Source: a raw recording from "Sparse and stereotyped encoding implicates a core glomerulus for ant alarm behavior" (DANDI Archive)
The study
The authors image odour-evoked calcium signals in the antennal lobe, the first smell centre of the brain, in living clonal raider ants (Ooceraea biroi). They ask how alarm pheromones are represented across glomeruli and how alike this is between individuals.

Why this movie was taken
It is one of many recordings, each with one odour: an alarm pheromone, a general odorant or the paraffin oil control. This one belongs to the general odorant set; the same ant has another isopropanol recording. The ant is a 55-day-old worker (line B; ObirOrco-QF2, 15xQUAS-GCaMP6s) with GCaMP6s in olfactory sensory neurons; their axons brighten as calcium rises. Right antennal lobe: up lateral, right anterior, though the picture may be rotated or mirrored. 48% isopropanol is given from 2.3 to 7.3 s. The clip has 40 volumes, about 1.2 s apart, over 47.18 s; 0.385 µm per pixel. Left: fluorescence. Right: rise over the first two volumes, black 0% or less, white +196%; falls are not shown. Both are maximum projections of 8 of 33 planes (35-140 µm deep), so depth is lost. Sideways movement was corrected within planes; depth drift can leave speckle, patches or bright edges. Bleaching was not corrected.

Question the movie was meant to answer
Does fluorescence in the antennal lobe change around the isopropanol stimulus, and if so where, when and for how long?

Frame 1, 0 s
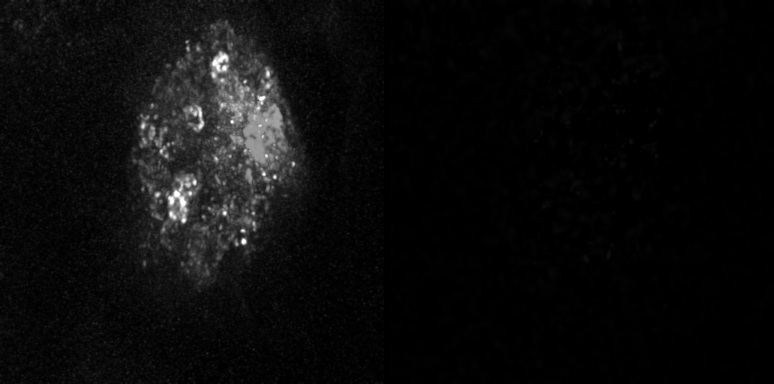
The antennal lobe is at rest, about 2 s before isopropanol arrives. Each olfactory sensory neuron runs an axon from the antenna into this lobe and ends in a glomerulus, a knot of neuropil where it synapses onto projection neurons and local interneurons. In insects generally, axons sharing a receptor converge on the same glomerulus, so an odour becomes a spatial pattern of active glomeruli; ants have hundreds. Receptors work with the co-receptor Orco as cation channels. Spikes reaching the terminals open calcium channels, and GCaMP6s, driven here through the Orco promoter, brightens. The signal therefore reports sensory input to the lobe, not its output.

Resting GCaMP6s already outlines the oval lobe. A few glomeruli stand out as bright, beaded rings, probably because sensory terminals are densest in their outer shell, though higher expression or resting calcium could also contribute. A broad patch near one edge is strikingly uniform, possibly packed axons or clipped signal, which could hide a rise there. The rise map is almost black, but this volume is part of its own baseline, so that mainly sets the noise level. The test is whether a general odorant recruits few glomeruli or many, and how long their calcium stays raised.

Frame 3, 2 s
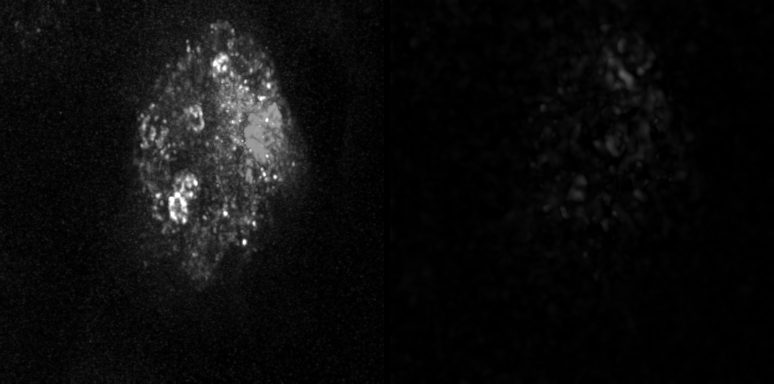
The lobe may be just starting to respond to isopropanol, but the evidence is still ambiguous. This volume begins at about the nominal odour onset and takes roughly 1.2 s to scan, so some sensory neurons could already be firing and loading their terminals with calcium. Weak, scattered rises now appear inside the lobe, strongest as a short streak near one end, with smaller patches near the middle and by the bright glomerular pair, while the tissue outside stays dark. The volume before showed almost none of this.

Tissue movement is an equally good explanation. The beaded outlines of several glomeruli have changed shape, as if a slightly different depth were being sampled, and many rises are thin arcs beside bright structures rather than whole filled glomeruli. This volume is also the first outside its own baseline. A true response should strengthen in the same glomeruli while the odour continues.

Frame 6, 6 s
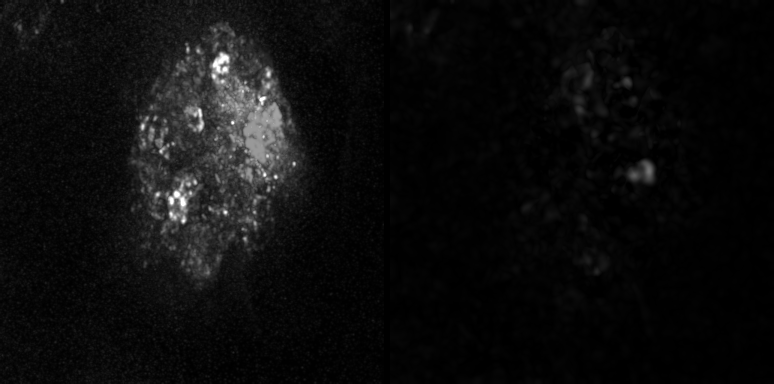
The sensory neurons feeding one small region of the lobe, perhaps one or two neighbouring glomeruli, have probably begun to respond to isopropanol. A compact, filled, two-part GCaMP6s rise appears just beside the broad uniform patch. It was barely detectable one volume earlier and now far exceeds the surrounding flicker. Synchronous firing of axons sharing a receptor would open calcium channels in their terminals together and fill a glomerulus this way.

The onset comes almost 4 s after the nominal start, while odour is still on. Odour delivery explains about 2 s of that: in two other ants of this age given isopropanol, and in this ant given ethylpyrazine, companion recordings already show responses by 4.8 s. The extra volume here suggests an input that starts weakly or late. The scattered rises at 2 s had fallen by about half at 4 s, which favours tissue movement over an early response.

A faint ring near one end and a weak patch near the opposite tip could be weaker inputs. However, a bright spot near that tip is dimming and faint rises appear outside the lobe, so depth drift remains possible there.

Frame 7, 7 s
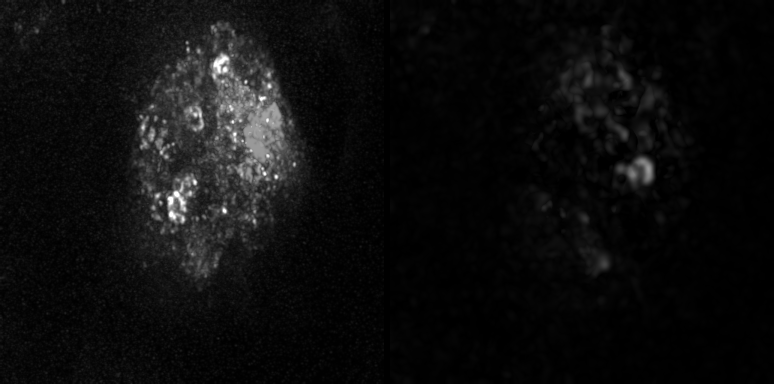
Sensory input evoked by isopropanol is building in the same small group of glomeruli, meeting the test set at 2 s: the response strengthens in place while odour is still nominally on. Beside the uniform patch, the GCaMP6s rise has nearly doubled in one volume, to about 50% over baseline, and has sharpened into a hook with a smaller neighbour, while a weaker third spot has joined them. Continued firing probably lets calcium enter these terminals faster than they clear it, and GCaMP6s itself adds some lag. The hook may trace a glomerulus's terminal-rich outer shell, although nearby clipping could also trim its shape.

The weak patch near the opposite tip has also strengthened, but the bright spot beside that end has now gone, so a change in sampled depth could have produced it. Toward the other end, arcs and patches between the bright glomeruli have roughly doubled together. The lobe there is slightly brighter overall, with rises outweighing falls, so weak input from other receptor types is possible, although the mid-lobe glomerulus's clearer ring shows that depth contributes too.

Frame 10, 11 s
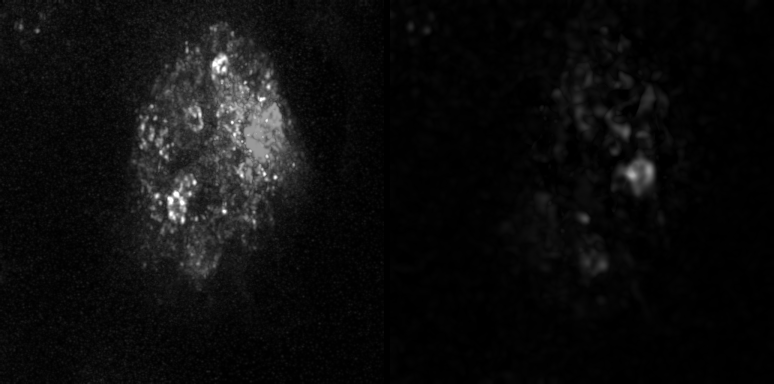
The responding sensory terminals have passed their brightest point but still hold raised calcium about 4 s after the nominal end of isopropanol. The main GCaMP6s rise peaks near 8 s at about 70% over baseline, then falls by about a fifth by 11 s while its hook fills into a nearly closed ring with its small neighbour still attached. This fits one glomerulus with a terminal-rich shell, perhaps with a second beside it, though a small depth shift could also have completed the outline.

The persistence need not mean prolonged firing after odour. With about 2 s of delivery delay, isopropanol could reach the antenna until 9 to 10 s, which matches the turn from rise to decline. Slow calcium clearance and GCaMP6s decay would then carry the signal on; receptor adaptation could add to the dimming.

The patch near the opposite tip stays about level after 7 s. The arcs among the other glomeruli keep the same places and fade in step with the main responder instead of flickering, so a weak, wider input is possible. Spots outside the lobe brighten too, however, and a steady depth offset could hold the arcs in place.

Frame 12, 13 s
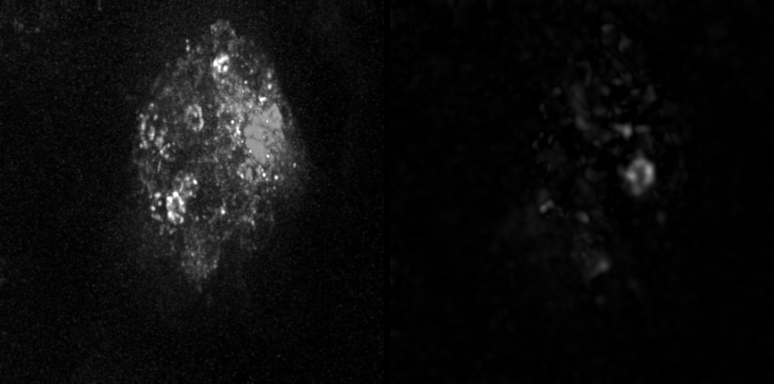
The main responding sensory terminals are losing calcium only slowly, almost 6 s after the nominal end of isopropanol. Their GCaMP6s rise dims modestly from 11 to 13 s, but remains the strongest in the lobe. This outlasts by about 3 s the odour end of 9 to 10 s inferred from the delivery delay. GCaMP6s decay and slow calcium clearance could cover that gap, although lingering odour or continued firing after it cannot be excluded.

The rise is now a closed ring around a dimmer core, about 11 by 13 µm, with the former small neighbour forming part of its rim. That favours a single glomerulus with a terminal-rich shell over two separate inputs, though a change in sampled depth could also reshape it. The weaker third spot beside it is fading faster.

The patch near the opposite tip neither grows nor fades, so it gives no sign of following the main responder's decline. A new small spot near the bright glomerular pair is probably drift, because beaded outlines there and along that edge change together.

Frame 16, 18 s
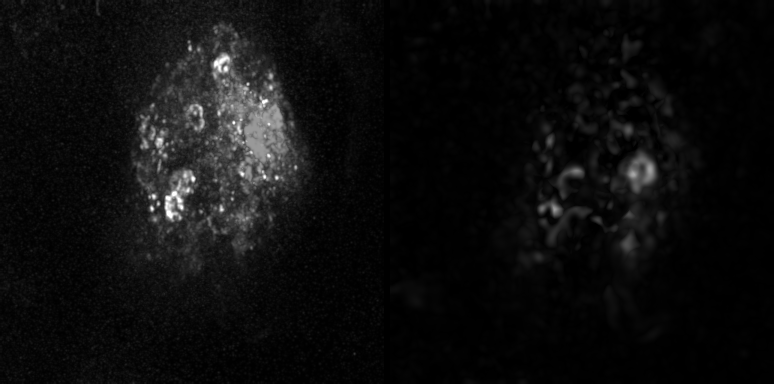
The main responding sensory terminals still hold raised calcium, while a sudden tissue movement, not a new wave of input, probably explains most of the other change. From 13 to 17 s their GCaMP6s rise falls by a further third, to about half its 8 s peak, and keeps its ring around a dimmer core, supporting one glomerulus with a terminal-rich shell. At 17 s this is almost 10 s after the nominal end of odour and about 7 s after the inferred one, so indicator decay alone now looks too fast to explain it. Lingering isopropanol, continued firing or slow calcium clearance probably contributes; in flies, a 5 s odour adds a delayed release from internal calcium stores in these terminals (PMC3226658).

Between 17 and 18 s, curved rises abruptly appear around the bright glomerular pair just as beaded outlines change and the opposite tip dims and changes shape. This fits the lobe shifting in depth. The main ring almost doubles in brightness in the same volume, so that jump is unreliable too. The loss of the tip patch, which had flickered rather than steadily faded, cannot be read as that input ending.

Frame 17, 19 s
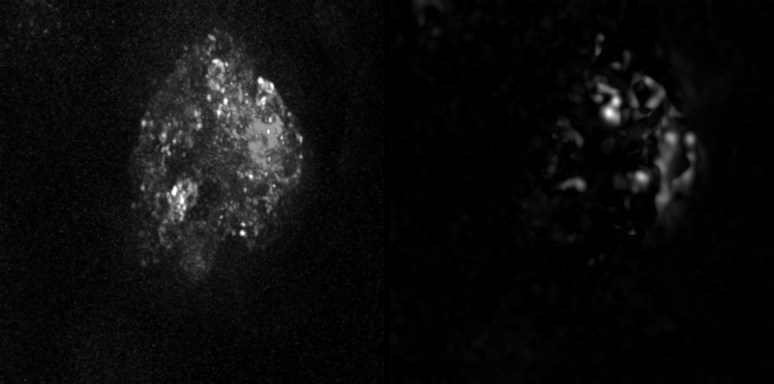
The ant's brain has probably moved abruptly in depth, so the sensory terminals now being sampled are not all those seen before. In one volume, the mid-lobe glomerular ring breaks up, the bright glomerular pair loses its separate outlines, the uniform patch shrinks, and new beaded structures appear along the nearby edge. Calcium entry can brighten terminals but cannot rearrange the resting anatomy of so many glomeruli at once. Muscle contraction or a shift in haemolymph pressure could move the brain this fast, though neither is visible here.

The strong new rises along that edge and toward one end are therefore poor evidence of fresh sensory input, especially about 12 s after the nominal end of isopropanol. They follow the rearranged tissue as bands and open outlines.

The main responding glomerulus's ring is replaced by a compact spot within its former area. This may be the same terminals cut at another depth, so its loss cannot be timed as calcium recovery. Only a return of the earlier anatomy would make that comparison fair again.

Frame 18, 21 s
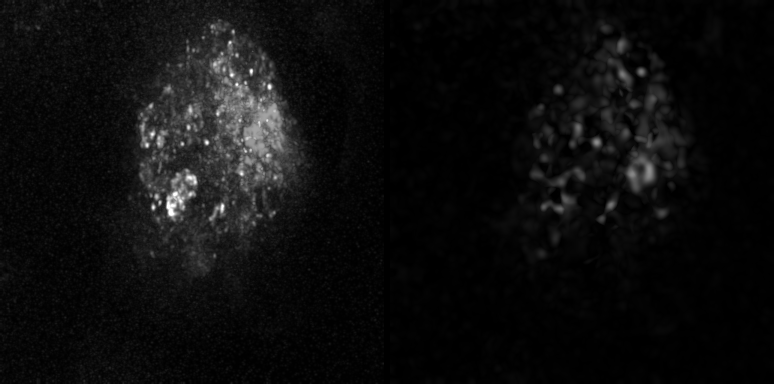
The brain has moved partway back toward its earlier depth, and the main isopropanol-responding terminals are again recognisable, probably still holding raised calcium. Their GCaMP6s rise reopens from a compact spot into a ring around a dim core beside the uniform patch. This supports the idea that the spot was the same glomerulus cut at another depth. If so, its calcium remains above baseline almost 14 s after the nominal end of odour, well beyond indicator decay alone, so lingering odour, continued firing or slow clearance remain possible.

The strong bands along the nearby edge and patches toward one end vanish as the uniform patch expands and the bright glomerular pair regains its two-part outline, confirming that most were movement rather than sensory input.

The return is incomplete: the tip and many beaded terminals still look rearranged. The weak rises now scattered across the lobe are therefore more likely residual displacement than broad recruitment, and the ring's brightness cannot yet be used to time recovery.

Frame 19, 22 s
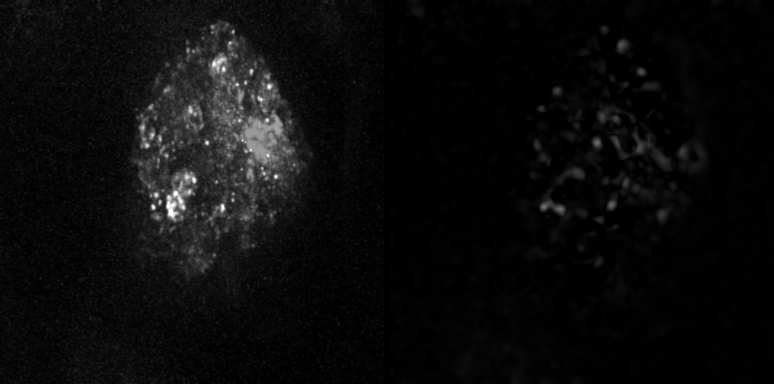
The brain has probably moved again in depth, taking the main isopropanol-responding terminals out of comparable view. Their GCaMP6s ring disappears within one volume, leaving only weak flecks. That is probably too abrupt for GCaMP6s decay and calcium clearance alone, and the resting anatomy changes at the same time: the mid-lobe glomerulus and one toward one end regain beaded rings, and the uniform patch becomes sharper and flatter.

Much of the broad, scattered rise also fades, but the tissue as a whole resembles its baseline no more closely than at 21 s, and the lobe is dimmer. The missing ring therefore probably reflects a different depth and cannot be read as calcium recovery. Several volumes at a stable depth would be needed to tell.

A faint ring now appears at the lobe's edge, some distance from the earlier responder, with bent streaks around the uniform patch. About 15 s after nominal odour offset, these are more likely displaced tissue than new sensory input.

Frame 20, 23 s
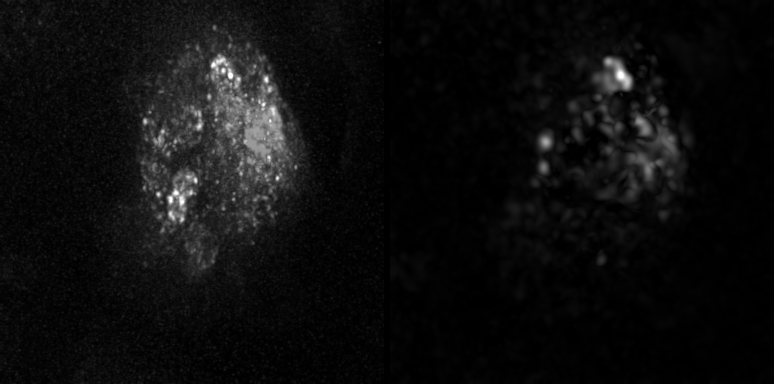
The brain has probably lurched in depth again, so the sharp new rise at one end of the lobe is unlikely to be a fresh burst of sensory input. Within one volume, a chain of beaded terminals there brightens strongly, two compact spots appear along the opposite edge, and a diffuse rise spreads around the uniform patch. The resting anatomy changes with them: the mid-lobe ring breaks into scattered beads, the uniform patch loses its sharp outline, and a rounded glomerulus appears at the tip beyond the bright glomerular pair. Delayed firing in one receptor type could fill a single glomerulus, but could not rearrange all these structures, about 16 s after nominal odour offset.

A short, thick arc beside the uniform patch lies where the outer side of the main isopropanol responder's ring had been, so it is probably part of those terminals, but the rest of the ring is lost in the diffuse rise. They may still hold raised calcium; this volume cannot give its level.

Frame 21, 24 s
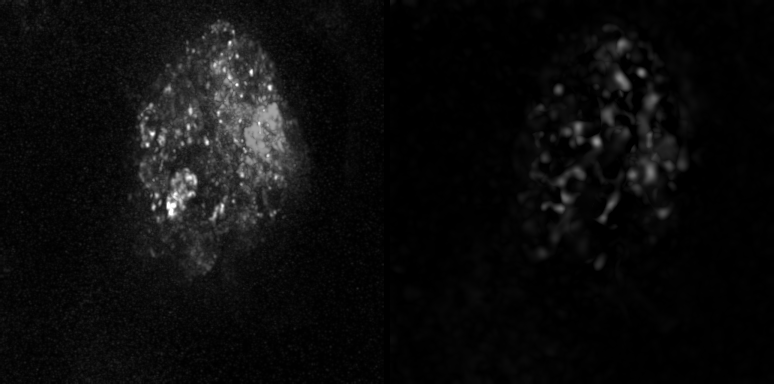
The brain has moved back to almost the same depth as at 21 s, and the main isopropanol-responding terminals show again that they still hold raised calcium. Two filled GCaMP6s rises now stand where the left and right sides of their ring had been, beside the uniform patch. Because the resting beads and the glomerular pair closely match those at 21 s, the two moments can be compared: the responder has fallen from about 55% to 34% over baseline in some 4 s. That is roughly in line with the slow decline before the movements, about 17 s after nominal odour offset.

The strong signal at one end of the lobe at 23 s now looks even less like sensory input. Within one volume that rise shrinks to a short, weaker streak, and both spots along the opposite edge disappear. GCaMP6s usually dims more slowly than this after a real calcium rise.

The curved strands around the bright glomerular pair, a thin streak near the middle and scattered mid-lobe spots fill no recognisable glomerulus, which fits displaced terminals better than broad recruitment. Several of them were present in the matching volume at 21 s.

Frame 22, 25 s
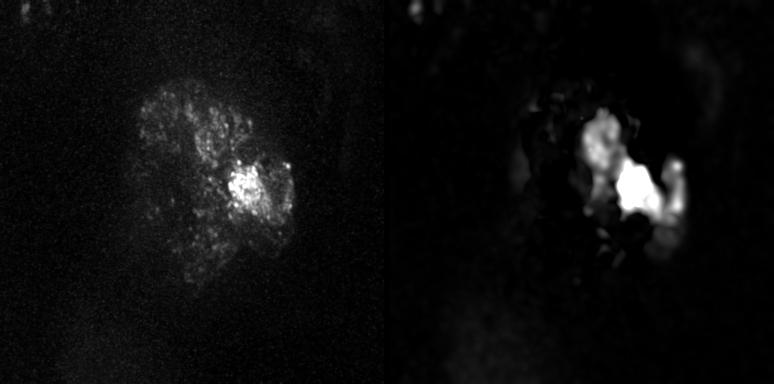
The ant's brain has probably made its largest movement yet, so the strongest rise in the movie is poor evidence of sensory input. Within one volume the lobe's outline contracts and the end nearest the uniform patch disappears, while the opposite tip stays in view. The bright glomerular pair and the uniform patch also vanish, and a dense, beaded cluster of terminals appears almost exactly where the main isopropanol responder had been. Faint structures outside the lobe come into view too. Firing could brighten terminals, but could not remove familiar glomeruli and reshape the lobe together. A strong body movement or muscle contraction is a plausible cause, though neither is visible.

The saturated rise and its weaker neighbours are compact and filled, much like activated glomeruli. However, they match newly visible bright tissue, probably terminals or axon bundles normally at another depth, compared with a dimmer baseline there. Calcium could also be raised in them, about 18 s after nominal odour offset, but this volume cannot show it. The main responder cannot be identified beneath the cluster, so its decline cannot be followed here.

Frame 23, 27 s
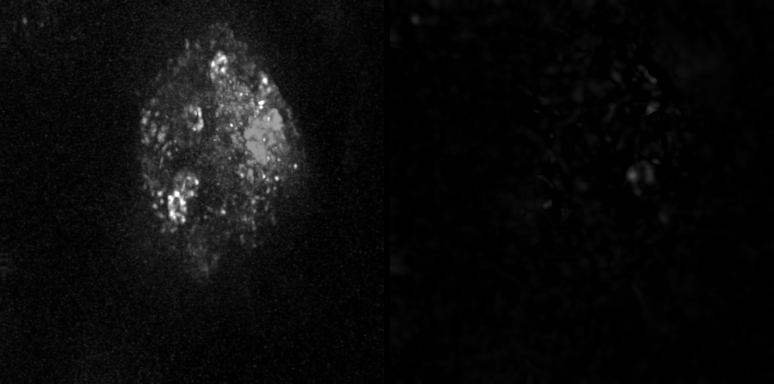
The brain has probably returned close to its baseline depth, and the main isopropanol-responding terminals seem to hold a small remainder of their calcium rise. The lobe's oval outline, bright glomerular pair, mid-lobe ring and uniform patch all reappear within one volume. The saturated rise and its neighbours vanish at the same time, strong evidence that they were displaced tissue rather than sensory input.

With the anatomy more comparable again, the clearest remaining GCaMP6s rise is a weak, incomplete ring around a dim core beside the uniform patch, matching the earlier responder. It stands at about a fifth of its 8 s peak, close to where the decline seen from 8 to 17 s would have brought it, so calcium has probably gone on falling slowly through the movements. A trace almost 20 s after nominal odour offset suggests lingering odour, weak continued firing or slow clearance, but a small residual depth error could also leave such a rim. If the ring is real, its disappearance at 22 s was movement, not recovery.

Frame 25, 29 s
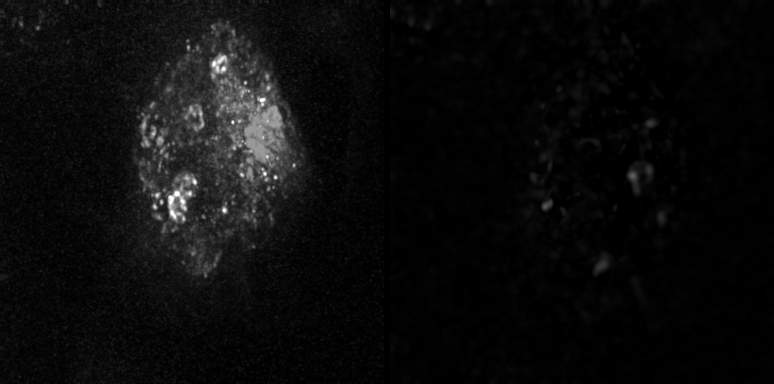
The main isopropanol-responding terminals probably do retain some raised calcium, almost 22 s after nominal odour offset. Their GCaMP6s rise stays beside the uniform patch through three successive volumes, while the bright glomerular pair, mid-lobe ring and uniform patch remain recognisable. At 28 s it looks like two streaks, and by 29 s it is again a rim around a dim core, at 14 to 18% over baseline throughout with no clear further dimming. This makes a one-volume depth error less likely, although a steady offset from baseline depth could still contribute. Lingering odour, weak continued firing and slow clearance remain possible, and two seconds is too short to measure a slow decline.

A weak patch reappears near the opposite tip at 29 s, perhaps the earlier second responder. It was absent at 28 s, when the bright resting spot near that tip was in view, and it returns as that spot drops out again. A small depth shift therefore explains it better than new input. The same applies to the spots beside the glomerular pair.

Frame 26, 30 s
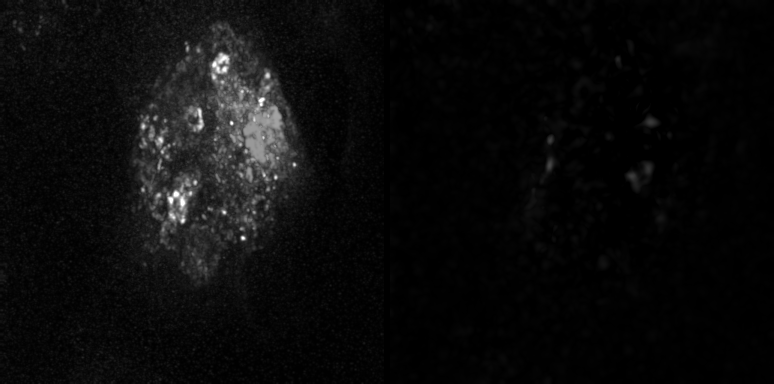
The main isopropanol-responding terminals probably still hold a little raised calcium, about 23 s after nominal odour offset, but another small depth shift makes their level unreliable. Their GCaMP6s rise stays in place beside the uniform patch, now as a broken, irregular hook rather than a rim around a dim core. Its slight dimming cannot be read as recovery, because the resting anatomy changes too: the bright glomerular pair loses the loop of its fainter member, the mid-lobe ring becomes lopsided, and beaded outlines along the edge farthest from the patch break up.

The spots beside the glomerular pair disappear, and new streaks follow the rearranged edge, so both are probably displaced tissue. The patch near the opposite tip nearly vanishes within one volume as that end changes shape, which supports the view that its return at 29 s was movement rather than renewed input. Persistence of the main responder through small shifts that erase these other rises makes it the more credible signal.

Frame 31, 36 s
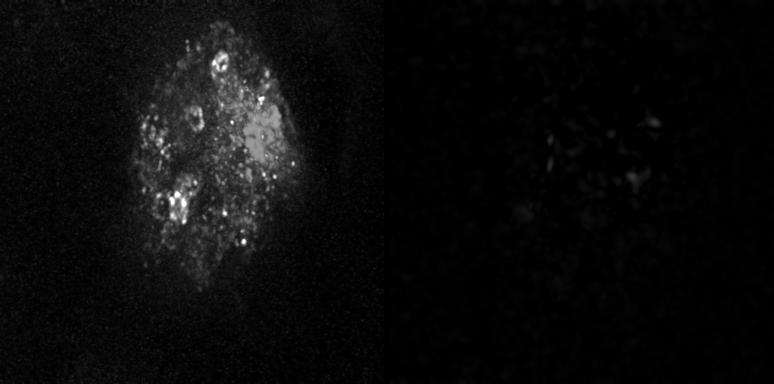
The main isopropanol-responding terminals are probably drifting slowly back toward resting calcium, with only a faint remainder about 29 s after nominal odour offset. Their GCaMP6s rise stays beside the uniform patch in every volume: it re-forms a rim around a dim core at 31 s, then flickers between patch and hook and is smaller and dimmer by 36 s, at about 7% over baseline. That is close to where the decline before the movements, with a time constant of about 13 s, would put it. The bright glomerular pair, mid-lobe ring and uniform patch hold almost still, and the bright resting spot near the tip is back throughout, so the tissue is nearer its baseline depth and this is a fairer comparison than before. Slow calcium clearance or dwindling odour could explain the decline, though uncorrected bleaching would also lower the signal.

A spot on the uniform patch's margin and beads along the far edge also persist, now about as bright as the responder. They do not share its decline, so a small depth offset probably explains them better than sensory input.

The opposite-tip patch is gone by 34 s, but that end also loses its rounded outline, so recovery there cannot be timed.

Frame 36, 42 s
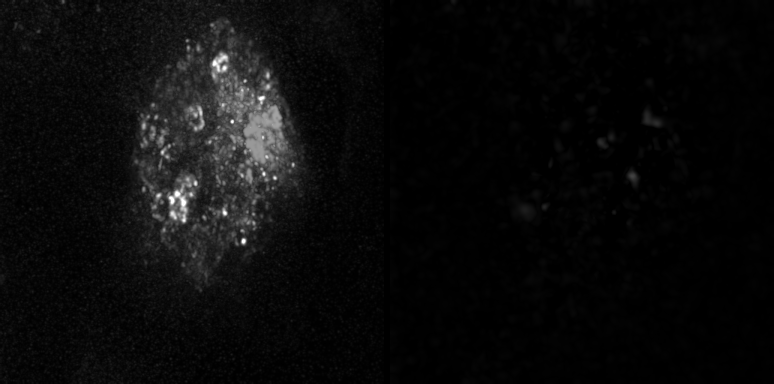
The sensory terminals show no new input, and the isopropanol response has nearly drained away. The outer side of the main responder's ring, next to the uniform patch, falls to its baseline level by 42 s. What stays is a compact spot or short streak on the ring's inner rim, about as bright at 41 s as at 36 s and only slightly smaller at 42 s.

This leftover spot behaves unlike the ring, which had been dimming steadily. Almost 35 s after nominal odour offset, a few terminals that clear calcium very slowly could hold it up, but a steady depth offset seems at least as likely, because the spot on the uniform patch's margin persists too. The lobe as a whole is about a tenth dimmer than at the start, probably from bleaching or altered depth, so a small residue of raised calcium could be hidden and the time of full recovery is approximate.

The far-edge rises fade by about 40 s as the beads there rearrange, while the diffuse patch by the bright glomerular pair strengthens slightly. Both fit a small residual drift, although most landmark glomeruli hold still.

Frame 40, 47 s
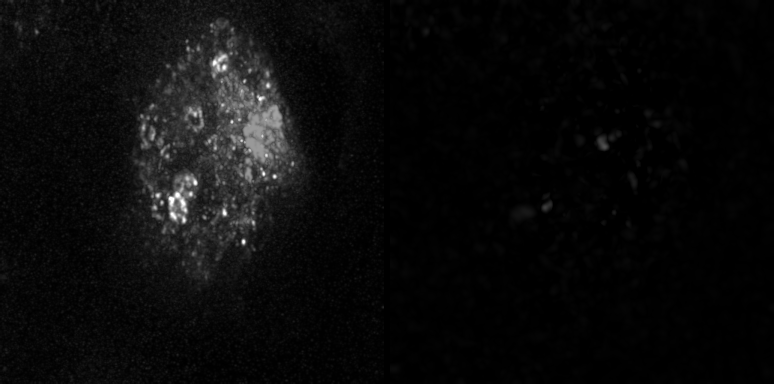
The sensory terminals show no coordinated new input at the end of the recording, almost 40 s after nominal odour offset; slow residual drift probably explains the remaining rises. They change in opposite directions. The spot on the uniform patch's margin fades by 44 s, while a compact spot farther inside the lobe appears abruptly, then loses about a third of its rise by 45 s and is fragmented by 47 s. The last piece of the main responder's inner rim narrows and dims. Meanwhile the far-edge beads resolve into a ring, the bright pair's fainter member gains a clearer outline, and faint structures outside the lobe brighten briefly. Late calcium entry in one input is possible, but none of the spots re-forms the original responder's ring, whose outer side stays at its baseline level.

Overall, isopropanol's clearest effect was local: one glomerulus rising from about 6 s, peaking near 8 s, halving by 17 s and approaching baseline by about 42 s. Fainter rises toward one end followed a similar early time course and may be a weak, wider input. Movement blurs the middle of the decline, and clipping or unshown planes could hide other responders.

